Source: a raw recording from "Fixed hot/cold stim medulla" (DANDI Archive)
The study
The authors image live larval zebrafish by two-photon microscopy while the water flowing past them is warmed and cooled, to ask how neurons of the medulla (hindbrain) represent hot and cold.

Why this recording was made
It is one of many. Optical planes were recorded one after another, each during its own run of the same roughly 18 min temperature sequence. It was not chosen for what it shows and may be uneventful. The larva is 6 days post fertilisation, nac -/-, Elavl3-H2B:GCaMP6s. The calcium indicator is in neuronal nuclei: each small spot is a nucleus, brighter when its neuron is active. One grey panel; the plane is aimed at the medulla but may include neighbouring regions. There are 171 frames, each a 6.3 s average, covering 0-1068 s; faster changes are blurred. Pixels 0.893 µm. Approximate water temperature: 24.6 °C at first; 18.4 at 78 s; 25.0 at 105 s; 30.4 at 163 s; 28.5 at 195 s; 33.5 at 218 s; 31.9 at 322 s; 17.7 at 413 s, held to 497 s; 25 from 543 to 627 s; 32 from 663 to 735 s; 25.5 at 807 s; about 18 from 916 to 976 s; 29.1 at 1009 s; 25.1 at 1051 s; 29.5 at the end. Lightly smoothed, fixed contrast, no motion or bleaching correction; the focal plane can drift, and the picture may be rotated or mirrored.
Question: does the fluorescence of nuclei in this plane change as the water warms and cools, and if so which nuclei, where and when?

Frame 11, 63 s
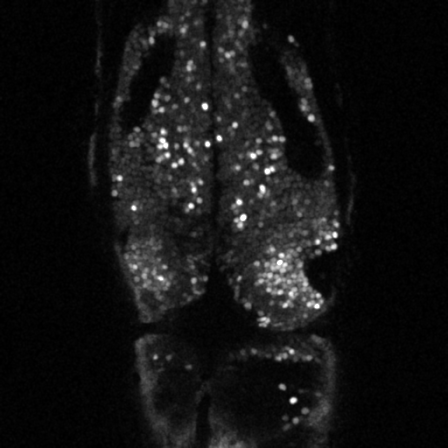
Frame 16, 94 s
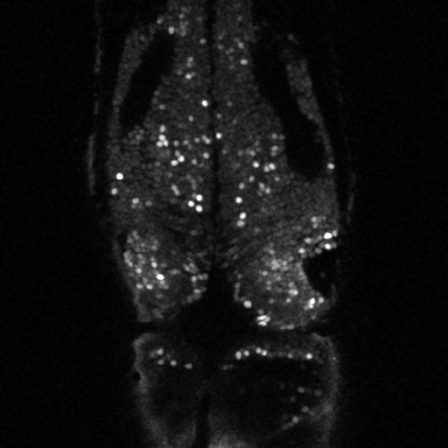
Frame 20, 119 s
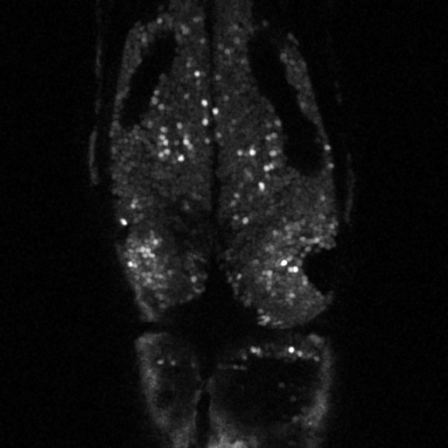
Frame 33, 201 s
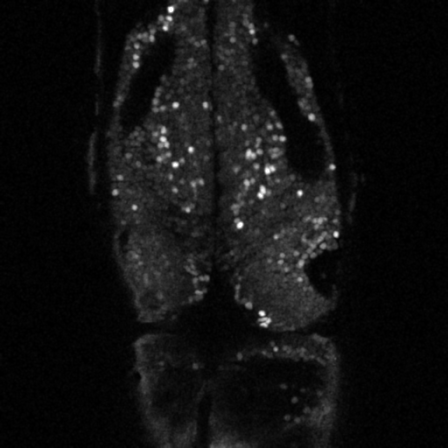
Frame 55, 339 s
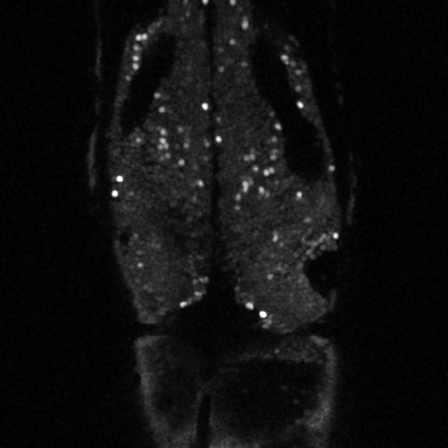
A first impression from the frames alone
Small bilateral cold group reassembles cell by cell in every cooling. Seen: the same sites light in all three coolings (about 50-101, 402-521 and 892-986 s), hold during steady cold, and are off in the following warmth. The notch-side cells precede or accompany the trio, and the trio fills in one cell after another. Inference: graded cold thresholds or slow integration in a compact, possibly identifiable hindbrain set. Its small size and bilateral arrangement make it a practical target.

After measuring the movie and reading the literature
Small paired hindbrain cell group signals steady cold
In one larval zebrafish, five of 392 measured neurons, sitting in two small groups either side of the hindbrain midline, switched on in three of three coolings of the water and stayed on while it stayed cold; a second fish had two similar cells, but on one side only.

Swimming was not recorded in what I could open, and two explanations of the ordered recruitment could not be separated. What is seen stands without them.

In this fish, five nuclei close to the hindbrain midline, three left and two right, rise in three of three coolings, stay bright through steady cold and fall on rewarming. Ranked by how far their weakest cold response exceeds their warm and 25 °C activity, they are the first five of 392 nuclei, and again when each is scaled to its own maximum; time-shifted data give no such nuclei. Nearby dark tissue does not follow the cold and displacement does not predict it, so drift and indicator temperature effects are poor explanations. Averaging to 6.3 s frames cannot create spreads of 18-41 s, but it does limit finer ordering, and the clipped display flattens plateaus; unclipped nuclear rims still show sustained signal, falling by about a third in two cells.

The reader's description needs narrowing. A third partner site also responds in warmth. The group is not the plane's only cold response: lateral clusters respond too. All five flicker at a whole-hindbrain event during warming. Cell-by-cell filling holds for its ends: the last trio cell is last in three of three coolings, though by less than one frame in the second, and both partners lead the trio in two of three. The order of the other two trio cells is resolved beyond a frame reliably only in the first cooling.

Onsets are spread while offs come within 2-11 s. Rapid rewarming and indicator decay may explain part of this, yet lateral cold cells in the same plane switch off less together. Graded thresholds and accumulated cold fit equally well. The partners needed colder water when cooling began from 32 °C, which speaks against a fixed threshold.

Repetition is the weak point. The whole bilateral group was found in none of five other movies. Fish 76 has two very clean cold nuclei at a comparable site, on one side, switching on 1-5 s apart, so without the stagger. Another plane of the same fish has one cell near a partner's position. Three movies show other anatomy. Identifiability is therefore a suggestion.

No source paper was found and the record reports no cells. The nearest opened study cooled larvae to 11 °C and saw a broad calcium surge, unlike this sparse, reversible response. Cold-responsive cells are what the dataset was made to find; what may be new is the compact paired layout. Volumetric imaging of several fish with slow steps and tail recording would decide.

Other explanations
1. Slow integration of one shared cold input rather than separate thresholds. Fits equally: fixed threshold plus common 19 s lag leaves 7.9 s rms error, integrated dose 8.3 s; 6.3 s frames and approximate temperatures cannot separate them. Likelihood 0.4 as cause of the stagger.
2. Swim, arousal or posture state. FOR: no tail record; all five rise briefly at the 999 s event. AGAINST: sustained through steady cold, low in heat, r=-0.13 with image displacement, a weak proxy. A sustained cold-induced state is not excluded. Likelihood 0.15.
3. Drift, focus or indicator temperature dependence. AGAINST: neighbouring nuclei differ, dark patch flat. Likelihood 0.03 for the response; 0.2 that focus contributes to late L3 in cooling 1.
4. Broad cold-induced calcium surge as in hypothermia. AGAINST: that was at 11 °C and broad. Likelihood 0.03.
5. Common-off simply from indicator decay and fast rewarming. In part likely: offs are as tight in fish 76 (1-6 s apart). But lateral cold nuclei of the same plane switch off over a wider time (sd 5-15 s against 1-3 s), so it is not automatic. Likelihood 0.4 as the main reason.
6. Overlapping hot and cold nuclei: likely only for R3.

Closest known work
Nearest opened: PMC8996001 (passages). Same: larval zebrafish, nuclear GCaMP6s, two-photon hindbrain imaging during gradual cooling. Differs: cooling to 11 °C as anaesthesia, broad calcium surge in pretectum and hindbrain; no small sustained cold group in the passages read. Left as new against it: a sparse, reversible, compact paired group at about 18-23 °C with uneven recruitment. 
PMC13121368 (passages opened): acoustic activity maps; mentions only that the preoptic area serves temperature navigation. 
PMC10624821 (not opened, abstract): fly thermosensory ON responses, transient. 
PMC12165694 (not opened, abstract): cold nociception in fly larvae. 
PMC13742151 (not opened, abstract): cold-responsive mouse parabrachial neurons, a hindbrain cold population in another vertebrate. 
From memory, untested: heat-swimming studies in larval zebrafish report hindbrain cells that rise or fall with heating; an attempt to open one under a guessed id failed.

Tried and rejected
Threshold against integration fits: not separable. Order tested over twelve threshold choices: L2 before L1 not resolved in cooling 2. Stagger tested in fish 76: not found; in plane 3 of fish 95 onsets are spread in coolings 2 and 3 but offs are not together (sd 20 s), so the on-spread, off-together pattern is not general among cold cells. Swim proxy from displacement: no relation, but weak. R3 dropped as not cold-specific. A possible fourth pair, (192,193) and (192,240), is weaker and inconsistent. Plateau tested for clipping with rim pixels. Fish 91 and planes 13 and 14 of fish 95 could not be matched anatomically.

